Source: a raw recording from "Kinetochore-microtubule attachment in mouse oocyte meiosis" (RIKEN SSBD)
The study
The authors ask how the stability of attachments between kinetochores and spindle microtubules is controlled in mouse oocytes, and how this relates to chromosome stretching, Aurora B/C kinase and phosphatase activity.

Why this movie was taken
It is one of several similar recordings, apparently made to follow the inner and outer kinetochore together in live oocytes. The folder and file names say meiosis II, although the archive title says meiosis I; this is unresolved. No drug or other treatment is stated; "Nuf" in the file name is not explained. Left: confocal fluorescence, a maximum projection of 30 planes 0.5 µm apart, so depth is lost and kinetochores can overlap. Green is Hec1-mEGFP (outer kinetochore); magenta is tdTomato-CENP-C (inner kinetochore). Right: transmitted light, middle plane only. There are 32 frames about 1 min apart, 0 to 30.9 min; the stage at the start is not recorded. Field 27 µm. One frame is missing (black). Whole-field jumps are probably re-centring. Images are smoothed, contrast is fixed per channel and bleaching is uncorrected. Nobody chose this recording for what it shows, so it may be uneventful.
Question the movie was meant to answer (inferred): how are the inner and outer kinetochore markers arranged relative to each other, and do their positions change over about half an hour?

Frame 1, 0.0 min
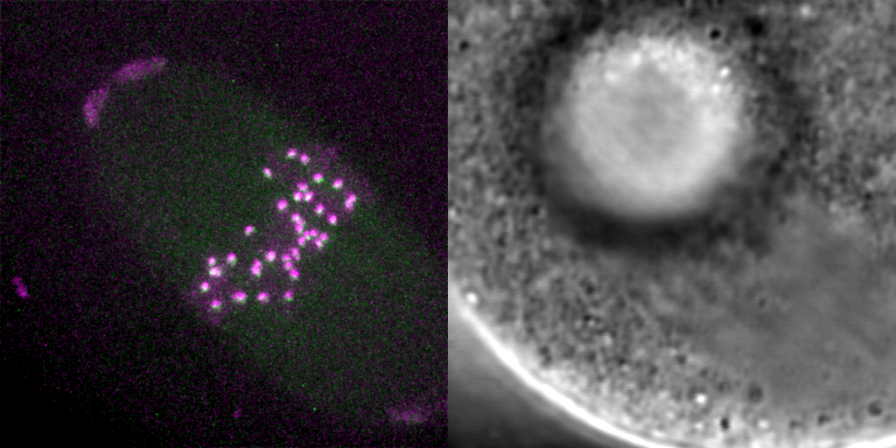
This is the spindle of a mouse oocyte, an acentriolar machine whose poles are built from microtubule-organizing centres (MTOCs) rather than centrioles. CENP-C sits on centromeric chromatin as the inner kinetochore platform. Hec1, part of the Ndc80 complex, lies further out and binds microtubule ends. In other work, Aurora B/C phosphorylation of Hec1 weakens this grip and phosphatases restore it; in oocyte meiosis I stretching alone does not end the phosphorylation, which persists until PP2A-B56 at kinetochores rises (PMC12056248). Recording both layers tests whether their arrangement changes as microtubules pull.

The spindle is already bipolar, about 25 µm long, outlined by a haze of Hec1 that is not on kinetochores and is clearly denser there than in the cytoplasm, probably because some expressed Hec1 binds along spindle microtubules. In transmitted light only the half away from the smooth sphere shows as organelle-free cytoplasm, because the sphere overlies the rest. Roughly 40 kinetochores form a loose band across the equator, as at late prometaphase or metaphase, with a few lying off the band. Hec1 and CENP-C largely coincide at each, as expected for layers separated by less than the resolution limit. Many kinetochores have a neighbour within about 1 µm, which would suit meiosis II sisters, but about 40 would also fit meiosis I and projection can create false pairs. The tdTomato-channel signal capping both poles, and a patch in the cytoplasm, probably marks MTOCs, although CENP-C is not expected there. The sphere is probably an injected oil droplet.

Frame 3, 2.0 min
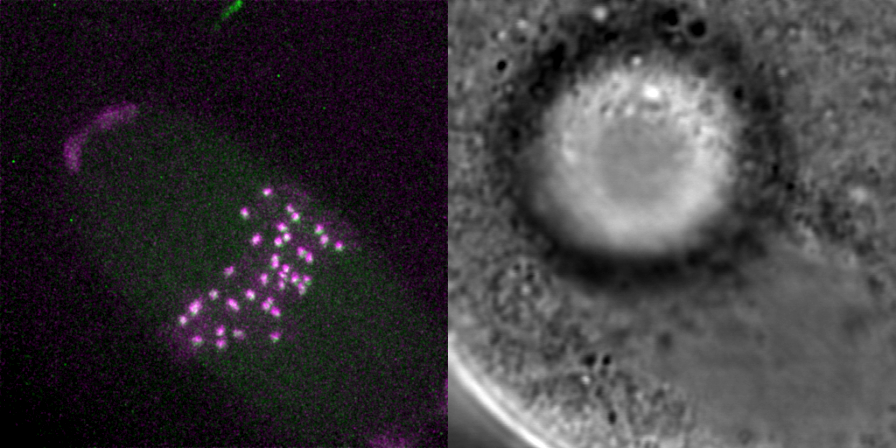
The spindle holds its bipolar form and its kinetochores stay at the equator, without advancing toward tighter alignment or starting to separate. The poles remain about 25 µm apart, and the whole oocyte, cortex and droplet included, shifts with the spindle, so that displacement is not spindle migration.

Within the band, neighbouring kinetochores change spacing by about half a micrometre, but few leave their neighbourhood. The kinetochores lying off the band toward the poles keep nearly the same places, so this movie shows no congression yet. A steady band with small local movements suggests balanced forces, probably as microtubule ends held by Hec1 grow and shrink against chromosome cohesion; rotation in a projection could also alter the spacing.

Hec1 and CENP-C still coincide, with no layer separation beyond what the optics would blur. The Hec1-channel streak far outside the spindle lacks CENP-C, so it is not a kinetochore; its identity is unclear. The cytoplasmic patch probably left the field rather than dispersing.

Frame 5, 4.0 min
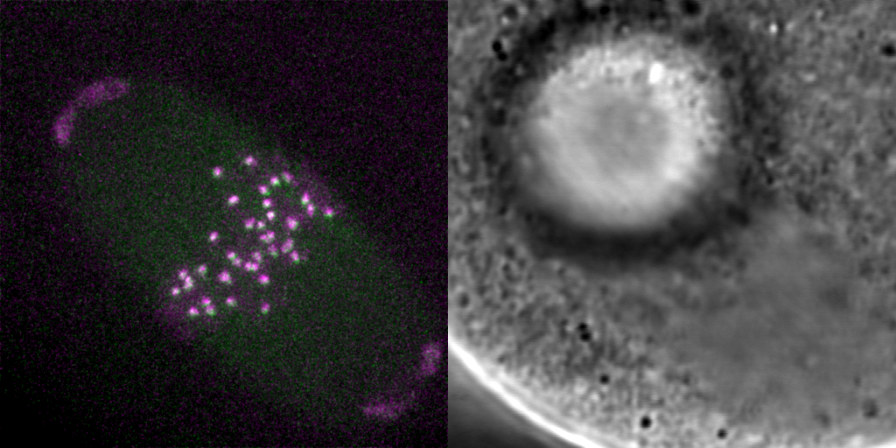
The spindle is still holding its chromosomes at the equator without starting anaphase, but individual kinetochores are now travelling along its axis. After allowing for the shared shift of the oocyte, two neighbouring kinetochores on one edge of the band move roughly 0.5 to 1 µm toward the nearer pole, almost all of it in the last minute. Most others keep their places. Such a short poleward excursion away from the band is not congression; it probably reflects shortening of attached microtubules or a chromosome turning, though rotation in depth could exaggerate it. Whether these two kinetochores belong to one chromosome cannot be told.

Both poles now lie in the field, each capped by a broad, curved tdTomato-channel band, which fits MTOC material spread across a barrel-shaped pole. Their spacing remains about 25 µm, so the spindle has not elongated. Hec1 and CENP-C stay together even at the displaced kinetochores, with no clear change in layer spacing.

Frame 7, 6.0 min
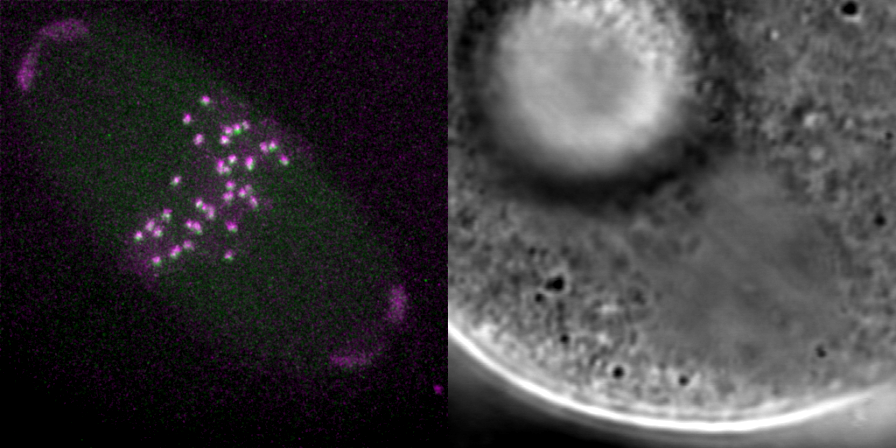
The spindle remains in metaphase-like balance, with kinetochores jostling along its axis but the band neither tightening nor splitting. The poles, droplet and cortex drift together, pole spacing is unchanged, and the band still spans about 10 µm.

Among the kinetochores lying off the band toward the pole nearer the droplet, one moves about 0.3 µm back toward the equator in the first minute; its neighbour then moves about 0.6 µm poleward in the second. Such opposite, staggered steps suggest that local microtubule growth and shortening, rather than a force on the whole band, drive these movements, though chromosome rotation in depth could also contribute.

A faint tdTomato-channel haze surrounds the band and extends past its outermost kinetochores, as it did at 4.0 min. It probably outlines chromosome arms through weak CENP-C binding to chromatin. Hec1 and CENP-C still overlap, with no consistent change in their offset.

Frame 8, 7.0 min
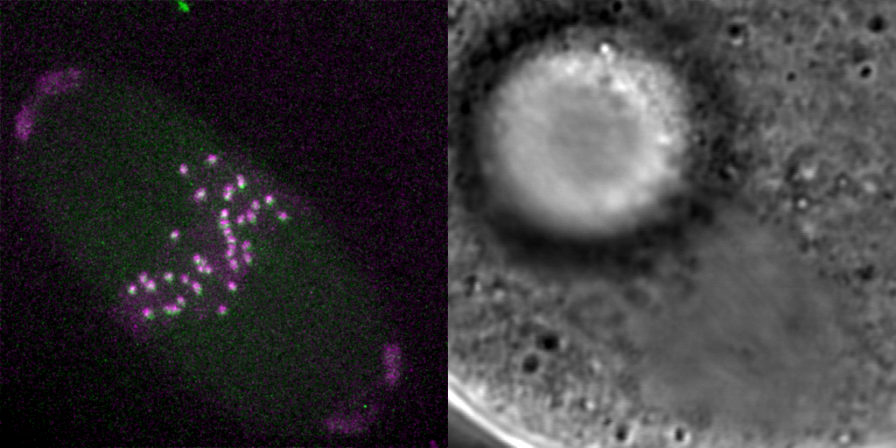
The spindle stays in metaphase-like balance, while kinetochores inside the band rearrange. Poles, kinetochores, droplet and cytoplasmic granules all shift together by about 3.5 µm, so the spindle is not migrating. Pole spacing stays near 26 µm, and no group of kinetochores heads for either pole.

Several kinetochores in the middle of the band, scattered a minute ago, now lie in a rough file. It runs oblique to the spindle axis rather than along the equator, so it is not plate tightening. Probably chromosomes swivelled as attached microtubules grew and shortened, though a slight roll of the spindle could produce the same line in projection. Off the band, on the droplet side, the outermost kinetochore moves about 0.5 µm toward the equator while its nearest neighbour slips about 0.3 µm the other way, toward the pole, again suggesting local rather than shared forces.

Hec1 and CENP-C remain together through these rearrangements, with no consistent change in layering. The CENP-C-free Hec1 streak is back in view outside the spindle, so it is a lasting structure.

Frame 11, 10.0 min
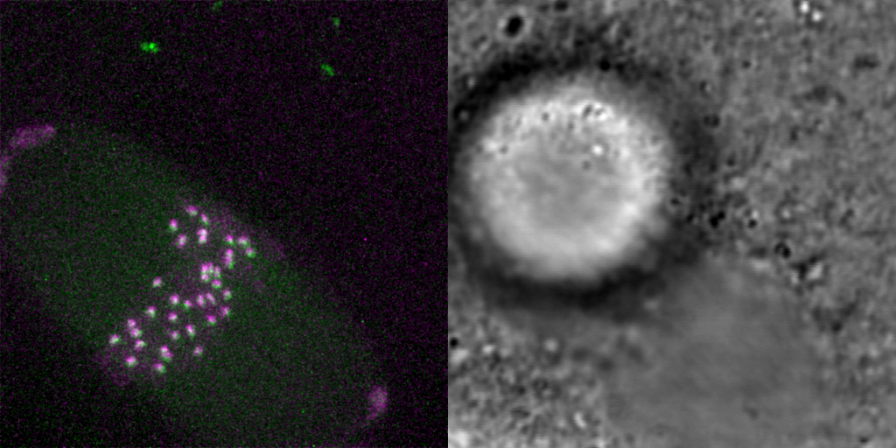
The spindle still holds metaphase-like balance while its chromosomes keep reorganizing locally, and the kinetochore lying farthest toward the droplet-side pole now moves about 1 µm back toward the equator. Measured against the opposite pole, its two companions off the band follow by only about 0.3 to 0.4 µm. This undoes the earlier poleward excursion, probably as its microtubules switched to growth; it lies close to the pole-to-pole line, so a small turn of the spindle cannot account for the move.

The oblique file in mid-band has already loosened by 8.0 min and its kinetochores end up in a broader cluster, so it was a passing arrangement rather than alignment. At the droplet-side edge, one kinetochore appears to move poleward, mostly in the first two minutes, closing from about 2 to 1 µm of a neighbour that is itself moving inward. A shortening microtubule bundle or a swivelling chromosome could do this. The isolated kinetochore on the same flank, nearer mid-band, gains no clear ground toward the equator.

The band turns by a few degrees without the spindle lengthening, so some small displacements may be rotation. Hec1 and CENP-C remain together, with no consistent change in layering.

Several CENP-C-free Hec1 streaks now enter the field with the shared shift, so the earlier streak is not unique. They are probably cytoplasmic clusters of the expressed Hec1-mEGFP.

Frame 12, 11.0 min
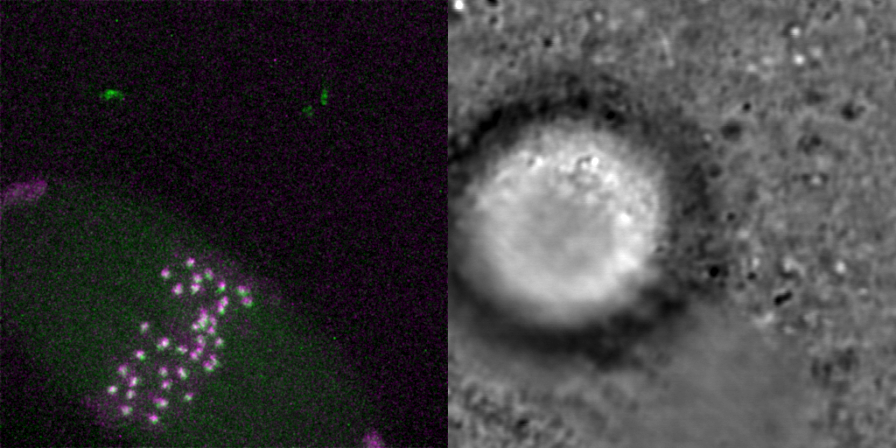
The spindle still holds its chromosomes in metaphase-like balance, with small opposing movements inside the band. Spindle and droplet shift together by about 3 µm, so the spindle is not migrating. After allowing for that, the isolated kinetochore and two neighbours on the droplet side of the band move about 0.4 µm toward the pole on that side. At the band's end nearest the droplet, some kinetochores instead shift about 0.5 µm toward the opposite pole. Shared poleward motion of close neighbours probably reflects shortening microtubule bundles or one turning chromosome, though depth rotation could mimic it. One elongated signal there now resolves into two kinetochores about 0.6 µm apart, whereas the mid-band group overlaps more.

These moves cancel out, with no anaphase separation, and Hec1 and CENP-C stay together. The clearest CENP-C-free Hec1 cluster moves about 2 µm relative to the spindle, so it is probably loose in the cytoplasm, carried by flow or motors rather than anchored to the spindle.

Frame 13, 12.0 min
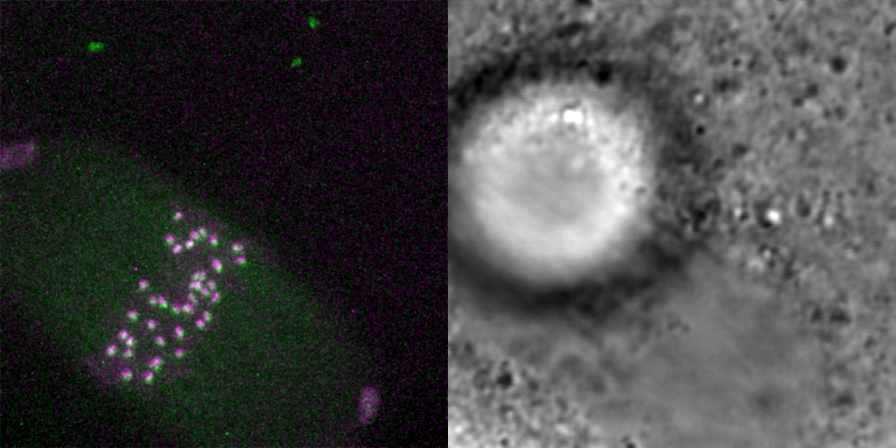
The spindle keeps its chromosomes in metaphase-like balance, but kinetochores within the band still make opposed moves along its axis. Poles, kinetochores and droplet shift together by about 2.4 µm, and pole spacing stays near 26 µm, so the spindle neither migrates nor elongates.

After allowing for that shift, the outermost kinetochore at the band's droplet end moves about 0.7 µm toward the droplet-side pole, while a near neighbour moves about 0.6 µm the other way. Such antiparallel steps probably reflect one microtubule bundle shortening as another grows, or a chromosome swivelling. A uniform drift cannot explain them, though local rotation in depth could contribute. The isolated kinetochore off the band holds its place, so its poleward step at 11.0 min has not continued.

Hec1 and CENP-C stay together at these moving kinetochores, with no consistent change in layering. Two CENP-C-free Hec1 clusters double their separation to about 2.6 µm, supporting loose cytoplasmic bodies.

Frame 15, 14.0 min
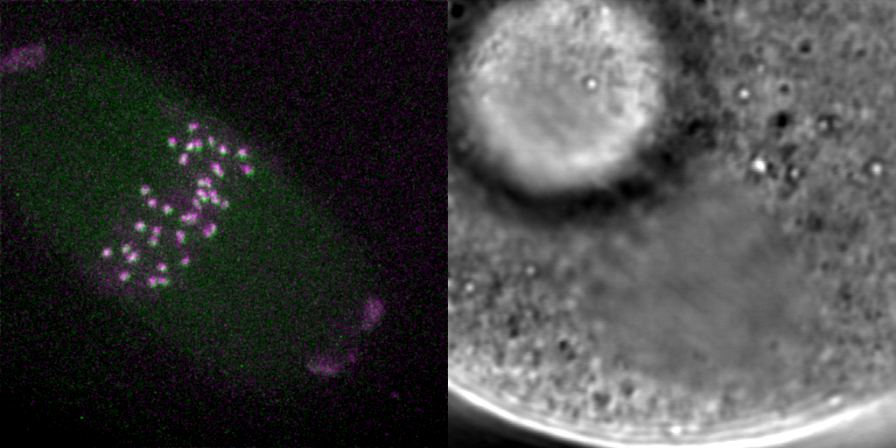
The spindle keeps its metaphase-like balance, and one kinetochore now shows a reversible excursion. The outermost kinetochore at the band's droplet end, which stepped toward the droplet-side pole by 12.0 min, stays put for a minute and then moves back about 0.7 µm toward the other pole. This reversal probably reflects attached microtubules switching between shortening and growth, or a chromosome swinging back; rotation in depth could contribute. At the band's far end, the outermost kinetochore instead drifts about 0.6 µm toward the droplet-side pole over two minutes, so the forces remain local. The off-band kinetochore again gains no ground.

Poles, droplet and cytoplasm share a shift of nearly 6 µm, while pole spacing stays near 26 µm. The far pole again shows two separate tdTomato-channel patches about 4 µm apart, supporting a broad pole built from several MTOCs. Hec1 and CENP-C stay together without consistent layer change. Before leaving the field, one Hec1-only cluster moves about 3 µm relative to the spindle within a minute, again suggesting a loose cytoplasmic body.

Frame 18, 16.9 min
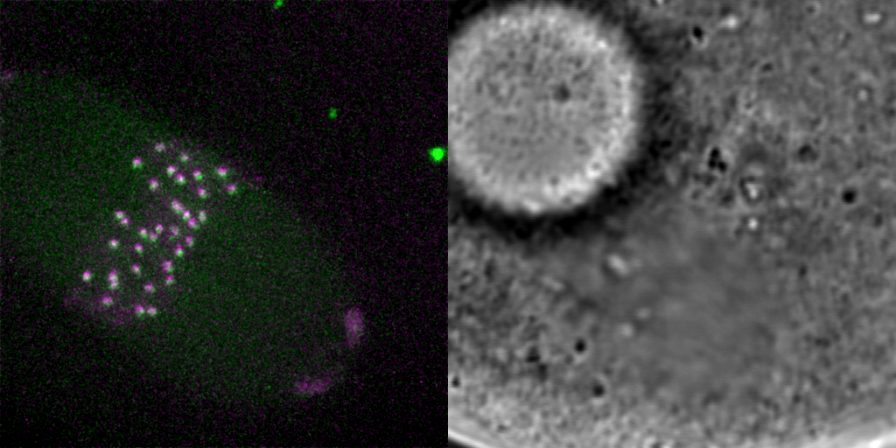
The spindle still holds its chromosomes in metaphase-like balance, but the kinetochore band has tilted against the spindle axis. After allowing for a shared shift of nearly 2 µm, three kinetochores at the droplet end move about 0.6 µm toward the droplet-side pole, mostly after 15.0 min, while a close pair at the far end moves a similar distance toward the other pole. The band swings about 7 degrees, the pole axis only about 2. Opposed microtubule pulling at the two ends could do this, but so could a slight roll of the spindle in projection; the imaged plane has also changed.

Two neighbours on the droplet side of mid-band close from about 0.9 to 0.4 µm, through relaxation between them or turning in depth. The outermost off-band kinetochore gains no ground, and no groups separate. Hec1 and CENP-C stay together without consistent layer change. Hec1-only bodies, one now bright and round, lie well outside the spindle.

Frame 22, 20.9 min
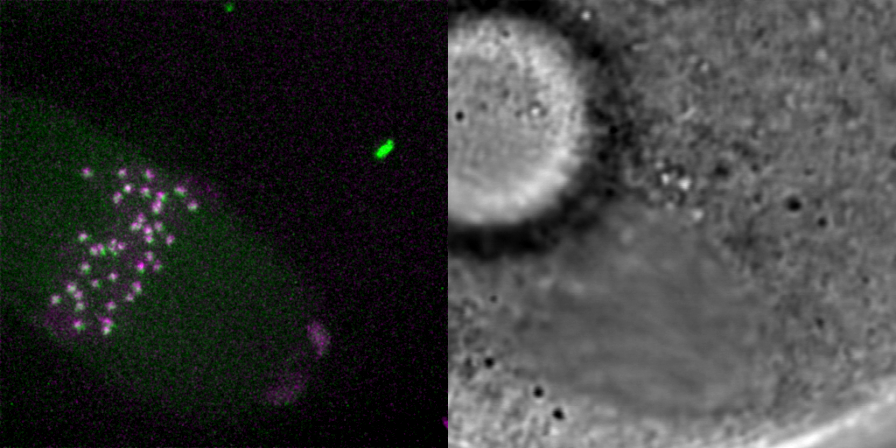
The spindle still holds metaphase-like balance, but a kinetochore lying off the band toward the droplet-side pole moves farther poleward. Allowing for the shared shift and slight reorientation of the spindle, it gains about 0.8 µm, while a neighbour goes about 0.5 µm toward the equator. Their spacing widens from 1.7 to 2.2 µm, mostly by 18.9 min, and then holds. The first kinetochore is probably following shortening microtubules while its neighbour's lengthen.

At the band's far end, a close pair turns from roughly along the spindle axis to across it, as a swivelling chromosome would. A slow roll of the spindle could contribute, since the two MTOC patches at the visible pole also draw together, from about 4.5 to 3.7 µm, as they broaden. The distance from band to that pole stays near 13 µm, and no sets separate. Fine streaks in the clear zone are probably microtubule bundles now in focus.

Hec1 and CENP-C still coincide. The Hec1-only body changes from round to rod-shaped.

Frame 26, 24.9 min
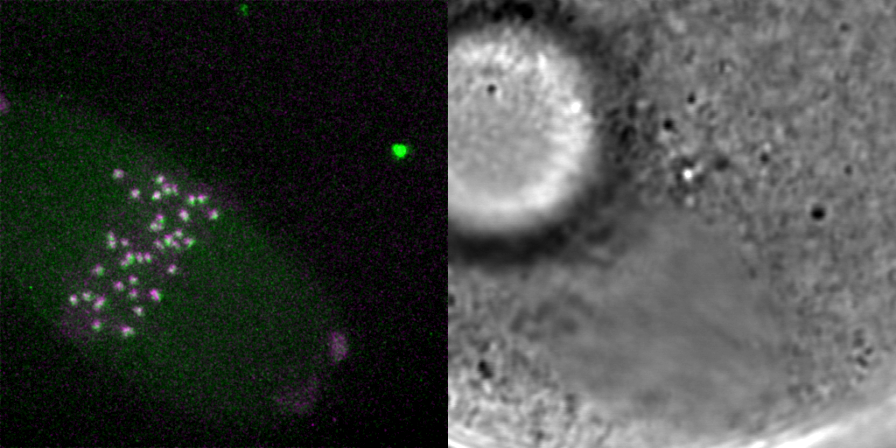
The spindle still holds metaphase-like balance, and the off-band kinetochore that had moved poleward by 20.9 min now comes partway back. Measured against the visible pole, it moves about 0.6 µm toward the equator, mostly from 21.9 to 23.9 min, then gives back about half. Its spacing to a neighbour on the band side falls from about 2.3 to 1.2 µm before reopening to 1.6 µm. Another kinetochore on the same flank moves inward by a similar distance, gradually. Attached microtubules probably switch between growth and shortening, so this is oscillation rather than completed congression, although rotation in depth could contribute.

The droplet-side pole cap re-enters at the field edge, still roughly 25 µm from the other pole, and no chromosome sets part. Hec1 and CENP-C remain together without consistent layer change.

The Hec1-only body turns as a rod up to about 2 µm long, then appears round. Its earlier shape change was therefore probably a rigid aggregate tumbling, seen end-on when round.

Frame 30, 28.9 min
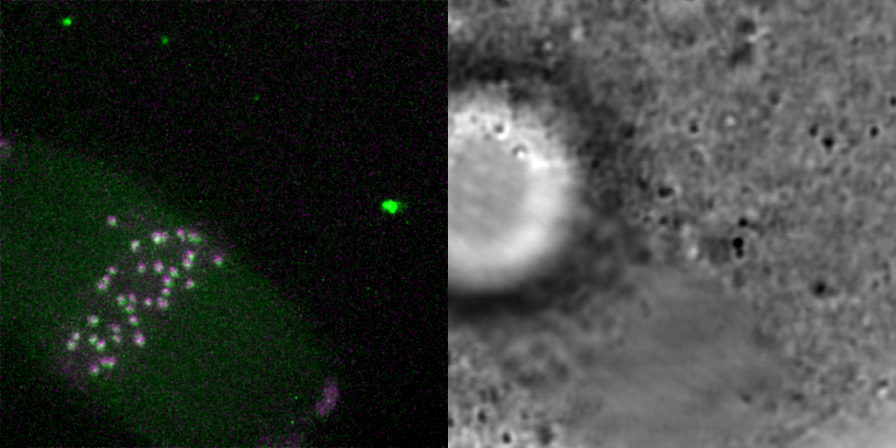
The spindle still balances its chromosomes near the equator without entering anaphase, and the kinetochore band as a whole is slowly narrowing along the spindle axis while individual kinetochores keep oscillating. The standard deviation of kinetochore positions along the axis, about 1.6 µm at 16.9 to 19.9 min and 1.5 µm at 24.9 min, is down to about 1.2 to 1.35 µm. The distance from band to visible pole stays near 12.7 µm, so foreshortening of the spindle does not explain this. Modest gathering toward the equator fits, though the band had looked broader after its tilt at 16.9 min, so a changing view of a tilted plate may account for part.

Measured against the visible pole, the outlying off-band kinetochore moves about 0.8 µm toward the equator by 25.9 min, then unevenly loses nearly all of that gain. Its neighbour drifts about 0.6 µm inward over the whole interval, so their spacing falls from 1.6 to 1.0 µm and reopens to about 2 µm. This second return strengthens the oscillation reading: attached microtubules probably alternate between shortening and growth, and the outlier has not yet joined the band.

At the band's far end, two kinetochores about 1.8 µm apart gradually close to under 1 µm, mainly because the one nearer the visible pole retreats toward the other. A turning chromosome or unequal microtubule pulling could do this, with depth rotation contributing.

Pole spacing stays near 25 µm, and Hec1 and CENP-C remain together without consistent layer change. The Hec1-only body again alternates between rod and rounder outlines, supporting tumbling.

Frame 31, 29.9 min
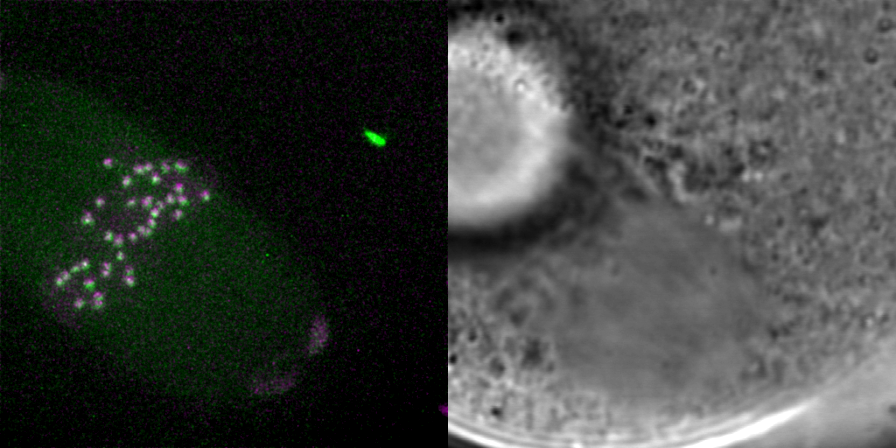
The spindle still balances its chromosomes at the equator, and the outlying off-band kinetochore turns inward again. After allowing for a shared shift of nearly 4 µm, it moves about 0.4 µm toward the equator while its neighbour stays nearly still, so their spacing falls from about 2.0 to 1.7 µm. This small step resembles the inward phase of its earlier swings, probably driven by attached microtubules growing and shortening, but not yet congression.

At the band's far end, one close pair appears to turn from oblique to more nearly across the spindle axis, as a swivelling chromosome or depth rotation would do. Hec1 and CENP-C remain together without consistent layer change.

The visible pole, with two MTOC patches about 4 µm apart, lies roughly 3 to 4 µm from the cortex, and the spindle points steeply toward it. Meiosis II spindles usually lie parallel to the cortex, so this geometry may favour meiosis I, but one optical plane cannot settle the stage.

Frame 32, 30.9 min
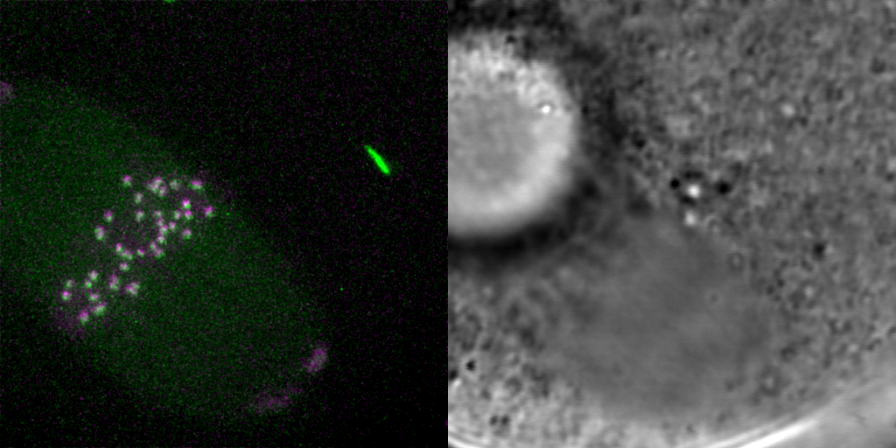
The spindle still holds its chromosomes in metaphase-like balance as the recording ends, with the kinetochore band at its narrowest. After allowing for a shared shift and a turn of about 3 degrees in the band, the outlying off-band kinetochore gains about 0.5 µm toward the equator, and its spacing to its neighbour falls from about 1.7 to 1.3 µm. At the band's far end, a few kinetochores nearest the visible pole move back about 0.4 µm toward the opposite pole. These opposite inward steps probably reflect separate microtubule growth and shortening. They continue a gradual trend: the central four fifths of the kinetochores spanned about 4.2 µm along the axis at 16.9 to 19.9 min and now span about 3.1 µm, while the band keeps its distance from the visible pole. The band therefore tightens modestly, though tilt of the plate may contribute because the imaged plane has changed.

The poles remain about 25 µm apart, and no chromosome sets part. Hec1 and CENP-C still overlap at each kinetochore. Averaged over the recording, however, Hec1 sits slightly poleward of CENP-C in both halves of the band, by about 25 nm each way along the spindle axis, which fits microtubules holding the outer layer toward the pole. The offset shows no progressive change over half an hour; stretching at single kinetochores is too small to read here. The Hec1-only body is again a thin rod about 2 µm long, consistent with tumbling.

